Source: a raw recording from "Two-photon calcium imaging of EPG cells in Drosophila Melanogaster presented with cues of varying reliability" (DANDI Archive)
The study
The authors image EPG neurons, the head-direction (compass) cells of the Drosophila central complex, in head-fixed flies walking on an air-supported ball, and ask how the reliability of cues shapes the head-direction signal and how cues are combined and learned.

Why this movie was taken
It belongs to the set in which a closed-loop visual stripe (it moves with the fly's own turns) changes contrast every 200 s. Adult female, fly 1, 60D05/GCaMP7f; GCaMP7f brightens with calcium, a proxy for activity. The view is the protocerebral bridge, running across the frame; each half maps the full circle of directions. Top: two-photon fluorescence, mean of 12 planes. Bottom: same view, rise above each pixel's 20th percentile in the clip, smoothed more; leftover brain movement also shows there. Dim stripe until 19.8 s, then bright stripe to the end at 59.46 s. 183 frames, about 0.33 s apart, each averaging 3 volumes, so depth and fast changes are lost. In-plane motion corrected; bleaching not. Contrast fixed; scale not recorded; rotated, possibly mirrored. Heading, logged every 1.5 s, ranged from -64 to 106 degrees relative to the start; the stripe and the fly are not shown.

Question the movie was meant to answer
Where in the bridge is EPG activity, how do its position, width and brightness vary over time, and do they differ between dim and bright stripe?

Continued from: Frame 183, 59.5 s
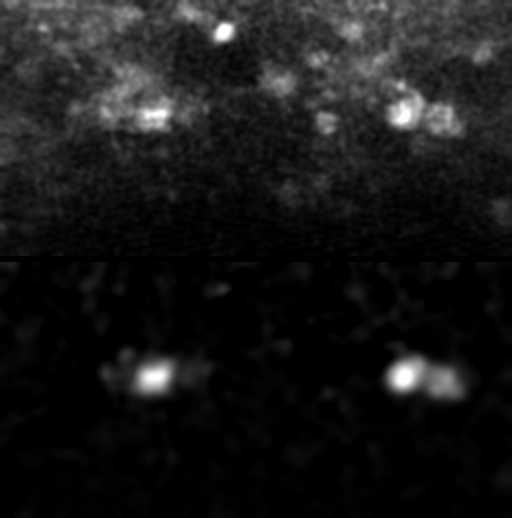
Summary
EPG neurons hold one heading estimate as an activity bump in the ellipsoid body, and their axons copy it into both halves of the protocerebral bridge. In other work, recurrent excitation and broad inhibition keep the bump compact, PEN neurons rotate it during turns, and ring neurons tie it to landmarks.

Here the two copies moved together almost throughout, as one rotating bump should. Their mean angular difference was about 24 degrees, close to the 22.5 degrees expected because neighbouring ellipsoid body wedges project to opposite halves (PMC9477501). Under the dim stripe, the bump rotated at 1–2 s, reached the cut ends of the bridge at 3.6–5.9 s, returned by 9.8 s, held from 10.1 to 11.4 s, then swung back and forth. Under the bright stripe, from 19.8 s, the swings continued. The bump flattened at 28.4–28.7 s, was strong again by 29.1 s, swept a wide arc at 32.0–35.9 s and shifted about 115 degrees at 47.4–48.4 s. It was nearly still at the end, with about one bright glomerulus on the left and two on the right. Most of this movement followed the fly's turns: bump position and logged heading correlate at about 0.8 in strength, with a gain near one and a lag of about 0.25 s.

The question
The movie answers this partly. Position is clear: activity occupies matched patches in both halves, mostly in the middle glomeruli, and often moves by one to three glomeruli within a second or two, with the fly's heading. Width is usually two to three glomeruli per side, reaching four or more around fast shifts (18.3, 49.7 s). Brightness varies, with dips at 3.3–4.9, 28.4–28.7 and 51.6–52.9 s.

Dim and bright periods show no obvious difference once the first 10 s are set aside. Peak strength then differs by about 3%, and width at half maximum averages 2.3 right glomeruli under the dim stripe and 2.1 under the bright one. The offset between bump and heading is also about equally steady in both. It looks less steady in the dim period as a whole only because of the first 10 s. A modest effect cannot be excluded, because the periods are short and unequal, bleaching is uncorrected, brightness depends partly on position and heading is logged only every 1.5 s. In closed loop, vision and self-motion agree, so good tracking does not show which of them anchors the bump.

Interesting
1. The bump briefly flattens twice, at 3.3–4.2 s under the dim stripe and at 28.4–28.7 s under the bright one, when nearly every glomerulus is weakly active. The second time it sat far from the cut ends, so weak labelling there cannot be the cause, and it re-formed within about one glomerulus. This could be a fast sweep smeared by slow calcium, or a real lapse in the recurrent activity. Confidence in the flattening is high, in its cause low. Test: examine single volumes with ball velocity at full rate, and image the ellipsoid body.

2. The bump often steps back within about 0.3–0.7 s during a sweep (14.4, 17.6–18.0, 36.6, 46.4, 52.6 s), under both contrasts. These could be real counter-turns or instability of the estimate; the heading log is too sparse to tell. Confidence in the steps is fairly high, because glomeruli rebrighten. Test: align them with turning velocity at full frame rate, and image PEN neurons.

3. The offset between bump and heading differed by roughly 40–60 degrees before about 9 s from its later value, then shifted by about 12 s, all under the dim stripe. This helps explain why the bump covered more of the circle than the 170 degrees of logged heading, with any gain slightly above one adding to it. A dim cue may let the estimate drift and then be corrected, but one shift is no proof. Confidence in the shift is moderate, in its cause low. Test: compare offset with full-rate heading across many dim and bright blocks.

